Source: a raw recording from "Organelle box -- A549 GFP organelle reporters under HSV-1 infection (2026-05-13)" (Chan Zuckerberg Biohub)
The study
Live human lung adenocarcinoma A549 cells, each well carrying one GFP-tagged organelle marker, are filmed uninfected or infected with mCherry-tagged herpes simplex virus 1 at MOI 3. For this marker there are 9 uninfected fields (well A3) and 16 infected fields (well B3).

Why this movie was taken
It is one of many fields in a systematic collection and serves as an uninfected comparison for the infected well; it was not chosen for any event. Four panels show one field: top left, GFP-tagged LAMP1 (lysosome marker), a maximum projection that may not span the cells' whole depth; top right, label-free phase reconstructed from brightfield, one plane; bottom left, the viral mCherry channel, one plane; bottom right, Hoechst (DNA), one plane. Spinning-disk confocal, 0.352 µm per pixel. Only 8 frames, every 3 h from 0 to 21 h, timed from virus addition to the infected wells. Cells can move, divide or detach unseen between frames. Fluorescence has gamma 0.7 and fixed contrast, and the brightest parts can saturate; bleaching, drift and focus are uncorrected. Fields of one well may overlap and are not independent replicates.

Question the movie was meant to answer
Without infection, what do the LAMP1 signal, cell shape, cell number and nuclei do over 21 h, as a baseline for the infected well?

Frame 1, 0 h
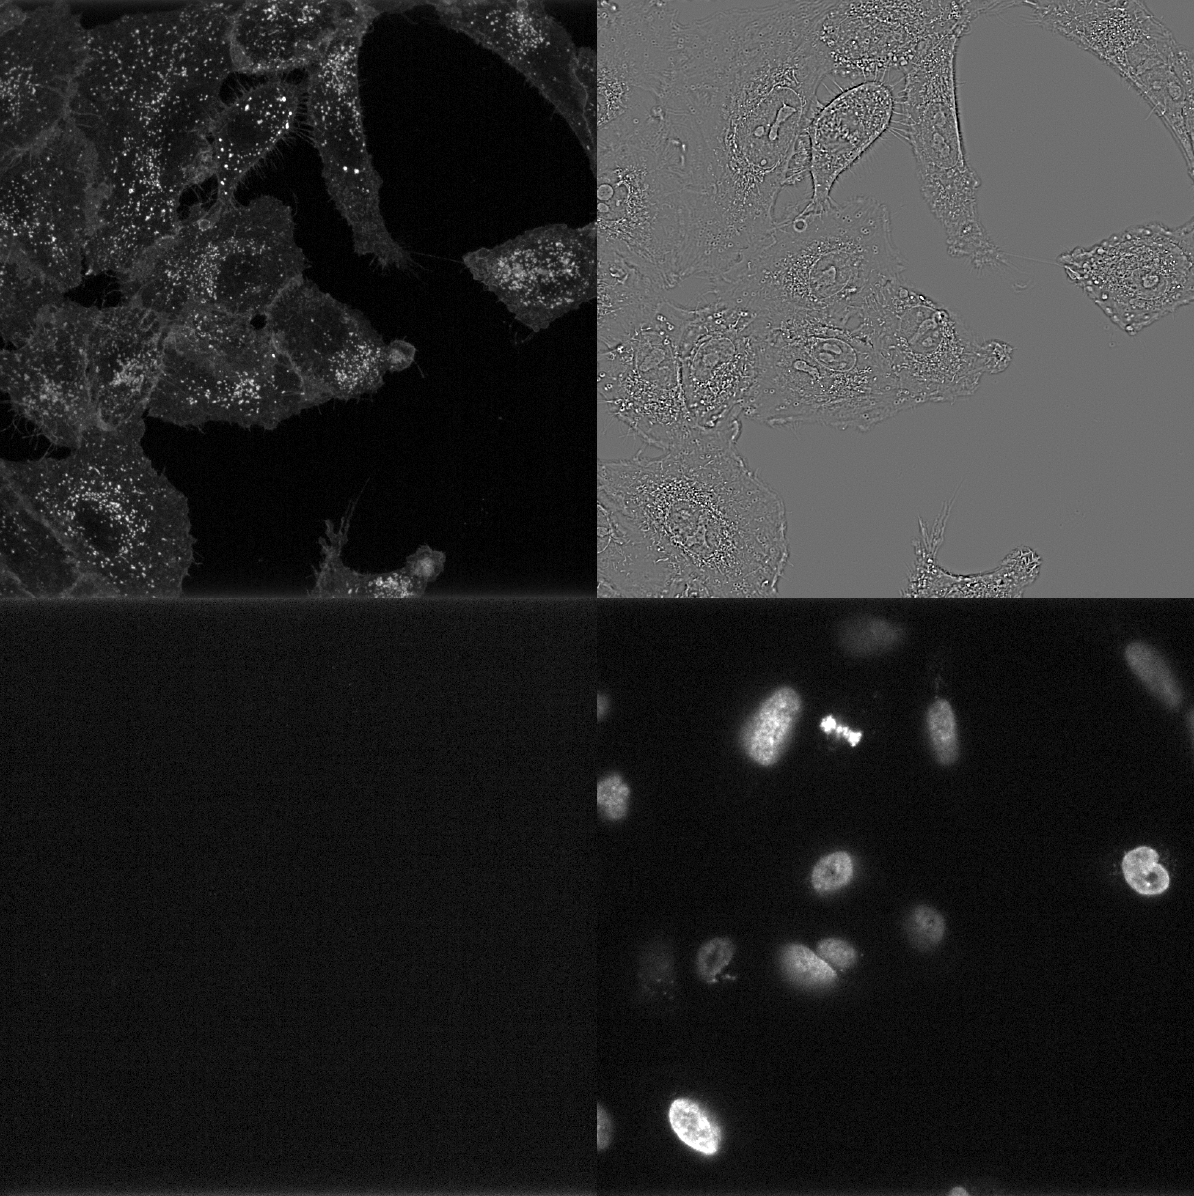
These A549 cells are an adherent epithelial line, and GFP-LAMP1 marks the membrane of their lysosomes and late endosomes. In such cells generally, these acidic compartments digest endocytosed and autophagic cargo, shuttle along microtubules between the nucleus and periphery, and sometimes fuse with the plasma membrane. HSV-1 can remodel membrane traffic, cell shape and chromatin, so this uninfected field asks how much of that changes without virus.

At 0 h the cells form a spread, loosely joined sheet bordering open substrate, with a few elongated or isolated cells; they cover about 60% of the field. Each carries many separate LAMP1 puncta, often denser around the nucleus. LAMP1 also faintly outlines cell edges and fine protrusions, probably a surface pool that tagged-protein expression may enlarge. The isolated cell and a cell above the mitotic one already carry some bleb-like beads at their edges.

The population is cycling: one compact cell in the upper sheet has condensed its DNA into a narrow, bright, uneven bar, consistent with a metaphase plate seen edge-on, while thin fibres still tether it to its surroundings. Its LAMP1 puncta are brighter than its neighbours', possibly because rounding stacks lysosomes in the projection. Most other nuclei are smooth interphase ovals; one is indented, and two abut, through either binucleation or overlap. A few cytoplasmic Hoechst specks lie beside nuclei. Viral mCherry is undetectable, as expected.

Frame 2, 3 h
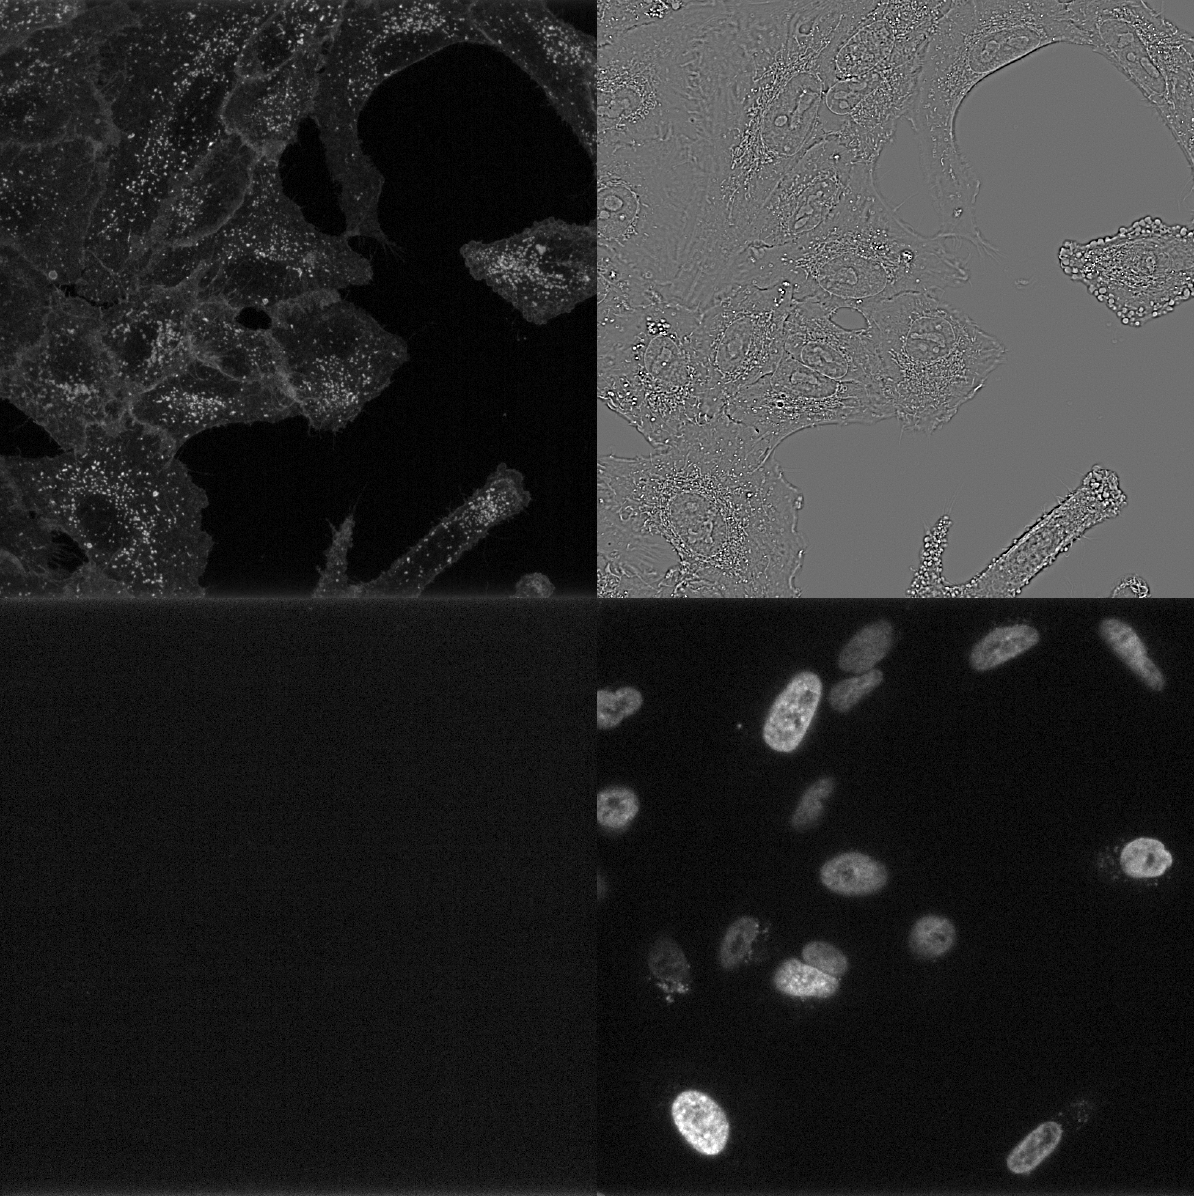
The cell that was in metaphase has very probably completed division. Its condensed plate is gone, and two small, dim interphase nuclei in flattened cells now lie on opposite sides of its former site, roughly where the spindle axis pointed. The split itself fell between frames. Both presumed daughters carry many small LAMP1 puncta, so lysosomes were probably partitioned; the loss of the earlier bright puncta fits respreading.

The sheet is also moving into open substrate. The elongated cell's nucleus has travelled about 37 µm toward the upper edge, leaving a thin, LAMP1-poor tail, and its body now helps bridge the gap to the upper-right cells. Central cells have extended broader margins. LAMP1 borders now suggest that the abutting nuclei belong to separate cells, weakening the binucleation reading.

Blebs now line the isolated cell's whole visible edge, where only a few were present before, and also mark the elongated cell that has come further into view at the lower edge. Cortical contraction or stress could drive both; their intact, uncondensed nuclei argue against late apoptosis. The beaded cell above the mitotic site has meanwhile smoothed. Viral mCherry remains undetectable, so none of this needs virus.

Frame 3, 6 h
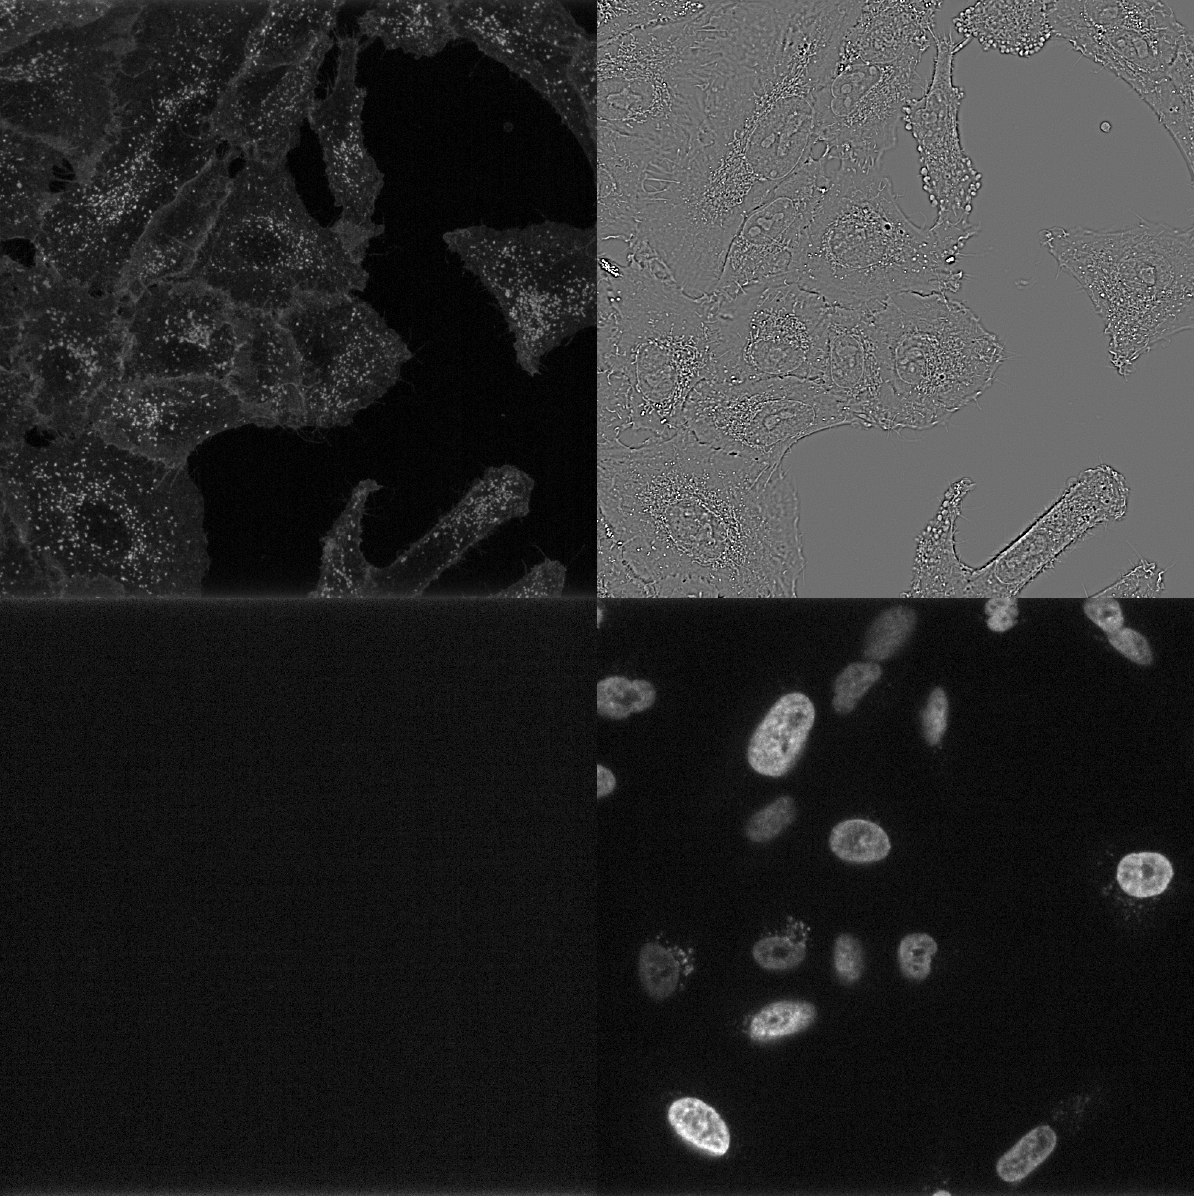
The bridging cell has most likely divided. Its place now holds two blebbing cells, a spindle with a narrow nucleus and a partly visible cell at the upper edge, connected by a thin strand. The narrow nucleus has only about 57% of the area and 60% of the Hoechst signal of the bridging cell's nucleus at 3 h, as expected of a daughter, whereas uninvolved nuclei kept or gained area. Daughters often bleb while respreading, which would explain both beaded rims. Mitosis fell between frames and the second nucleus is cut by the edge, so entry of a neighbour is not excluded.

The isolated cell has recovered from blebbing: its beaded rim has largely given way to a broad, thin triangular margin while its nucleus stays smooth. That reversal fits a transient cortical contraction followed by actin-driven respreading, and argues against commitment to apoptosis. The elongated cell near the lower edge also has a smoother tip.

Within the sheet, the two abutting central nuclei have separated into neighbouring cells, so they were overlapped rather than binucleate. Those cells have closed the gap between them.

LAMP1 puncta remain discrete, often perinuclear. The cytoplasmic Hoechst specks, present since 0 h, mostly lie on LAMP1 puncta, so they may be dye trapped in lysosomes. Viral mCherry remains undetectable.

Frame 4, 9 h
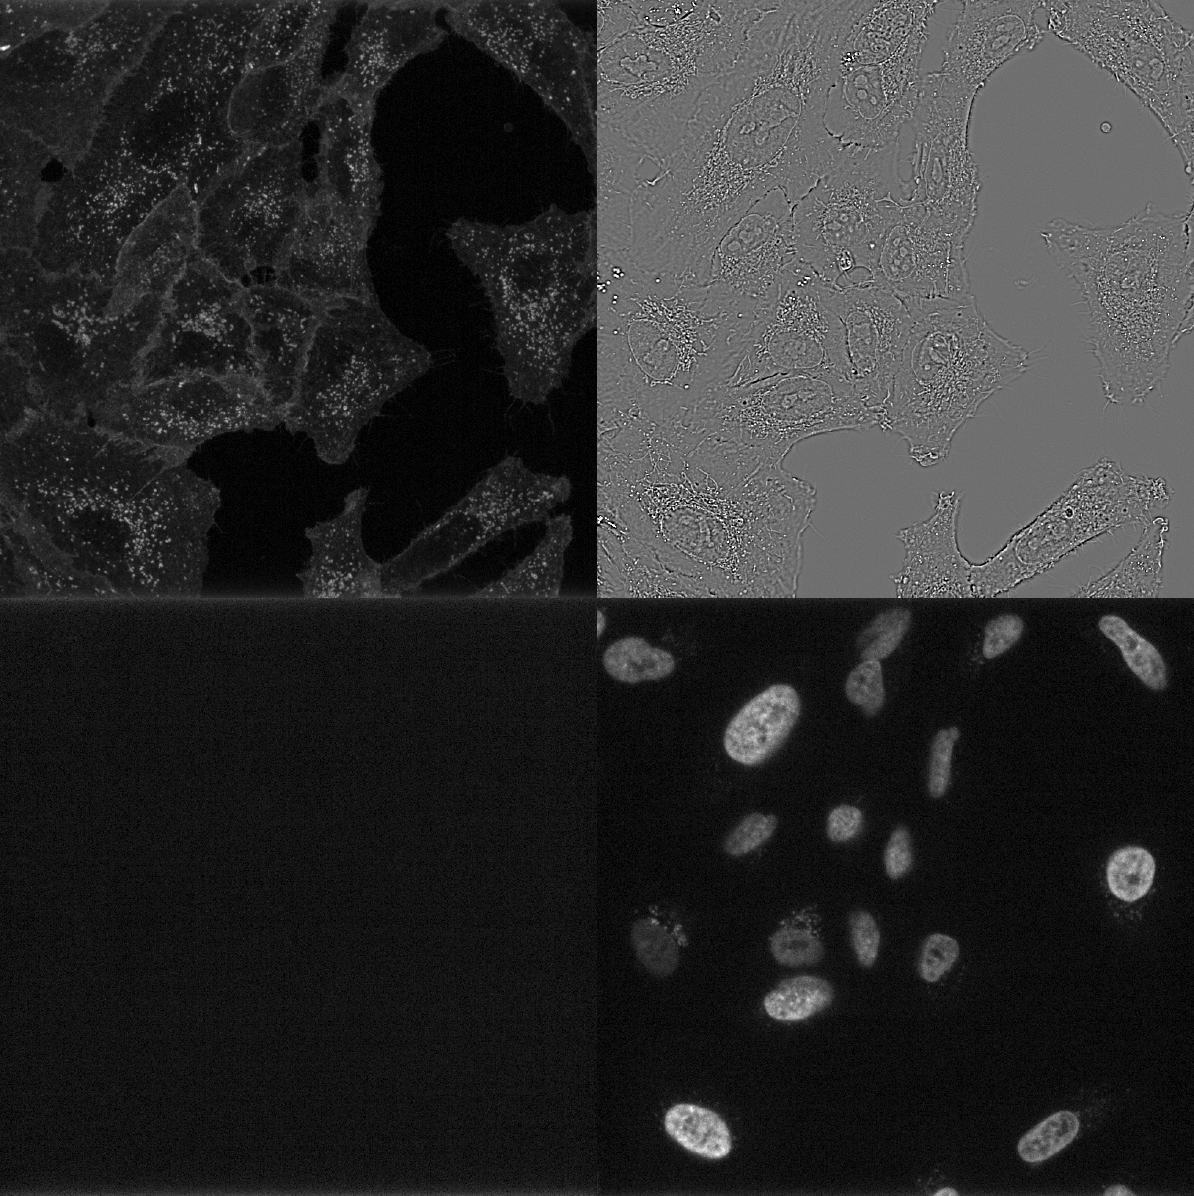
A central sheet cell has very probably divided: its single large oval nucleus is gone, and two smaller interphase nuclei, each with about half its area, now lie side by side in the same territory, each in a flattened cell with LAMP1 puncta. Mitosis and respreading both fell between frames, so this division fits a cycling population whose lysosomes are shared between daughters.

The two blebbing cells at the upper gap have also flattened and lost their beaded rims. Both nuclei are now fully in view, and each has about 60% of the area and Hoechst signal of the single bridging nucleus at 3 h. With the respreading, this makes them very probably sisters. They now form a smooth, concave free edge that meets the upper-right cell at a narrow point, a shape that suggests contractile tension between anchored points. The paired lobes at upper right now form one elongated nucleus, probably the same nucleus with its constriction relaxed.

The leading central cell and the isolated cell push margins with fine fibres into open substrate. LAMP1 puncta stay discrete without general collapse or dispersal, and viral mCherry remains undetectable.

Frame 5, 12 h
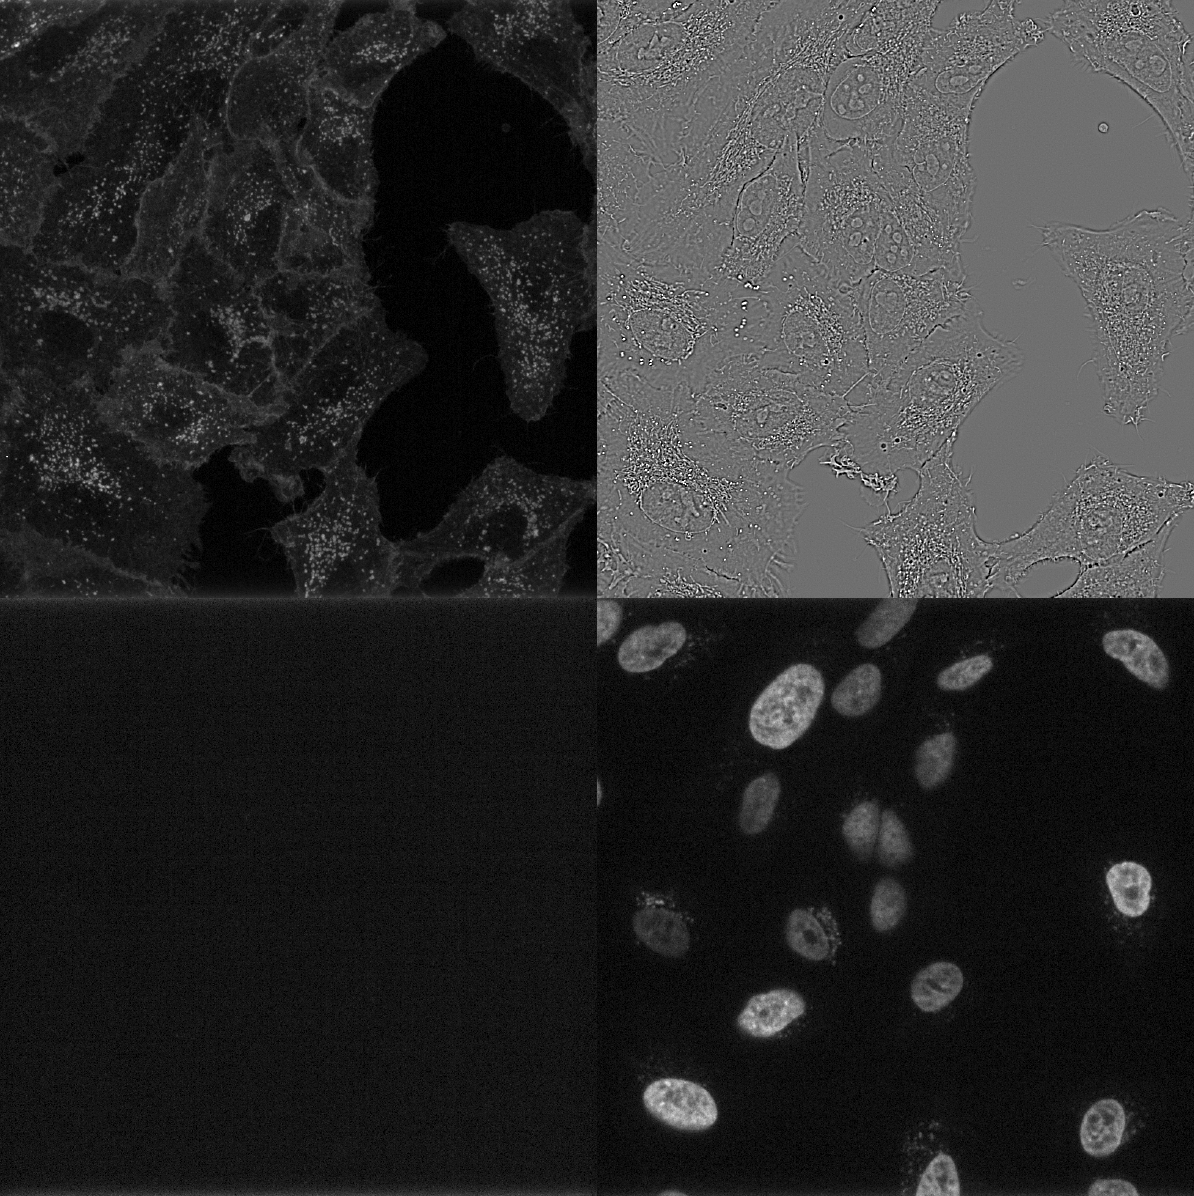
The sheet is spreading and rearranging without a clear new division: no chromatin is condensed, and the nuclei can largely be matched one to one with those at 9 h. Below the leading central cell, a cell from the lower edge has advanced to meet it, narrowing the open substrate between them. A folded, LAMP1-bearing margin beside this contact suggests membrane ruffling or partial retraction.

The elongated lower-right cell has broadened into a polygon and its nucleus has become rounder; the narrow nucleus along the free edge has widened too. Redistribution of actomyosin tension as cells spread could explain both. Two small central nuclei have come together, probably through crowding, since they were separate at 9 h.

LAMP1 puncta remain discrete, though the large lower-left cell now gathers more beside its nucleus. Near two dim nuclei, Hoechst specks sit where LAMP1 is dense, strengthening the trapped-dye reading. Viral mCherry remains undetectable, so shape change and local lysosome clustering belong to the baseline.

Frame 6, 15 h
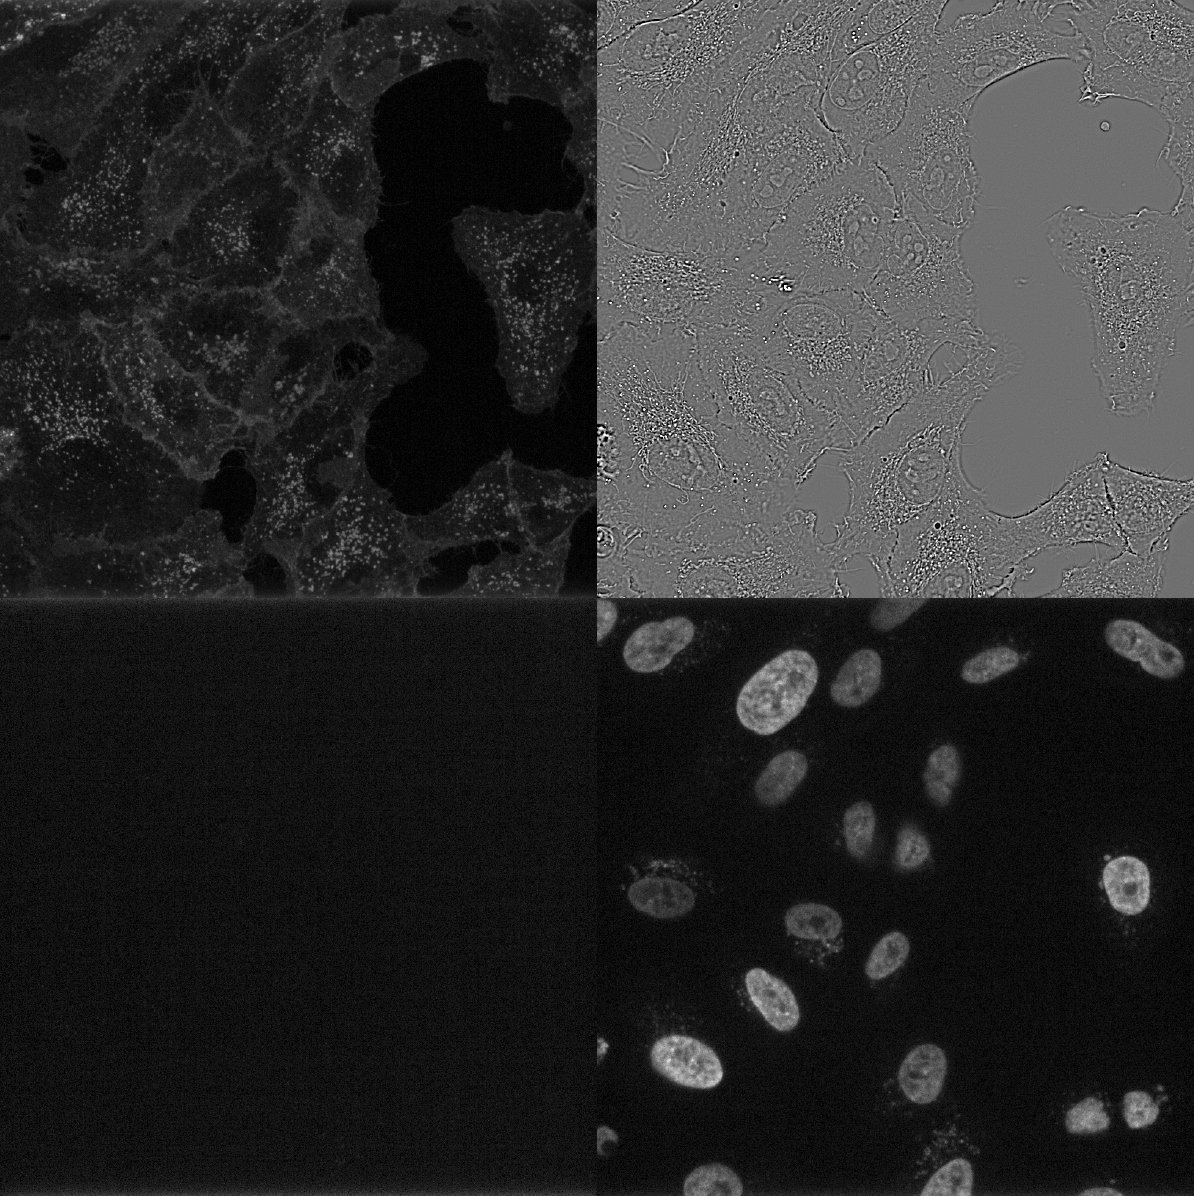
The polygonal lower-right cell has very probably divided: two smaller, irregular interphase-like nuclei replace its single nucleus, and a new cell border runs between them, with LAMP1 puncta on both sides. Mitosis itself fell between frames. The daughters are already flat and still joined to neighbours, so the sheet keeps its continuity as it gains cells.

The leading central cell's nucleus has moved roughly 31 µm toward the lower-edge cell, while its old front remains as a broad extension. Beside that extension, a small hole crossed by LAMP1-bearing strands looks like tension-thinned or retracting margins. At the upper edge, the point contact between cells from either side has widened into a broad one around a small hole, strengthening the free edge. The two small central nuclei have separated again, supporting crowding.

The upper-right nucleus is again constricted, so it may be persistently lobed, or two overlapping nuclei. Two rounded bodies lie at the left edge; in the lower one, a small patch of chromatin already curves around a dye-free space, which is unlike a mitotic figure, though both bodies are cut off. LAMP1 puncta stay discrete, and viral mCherry remains undetectable.

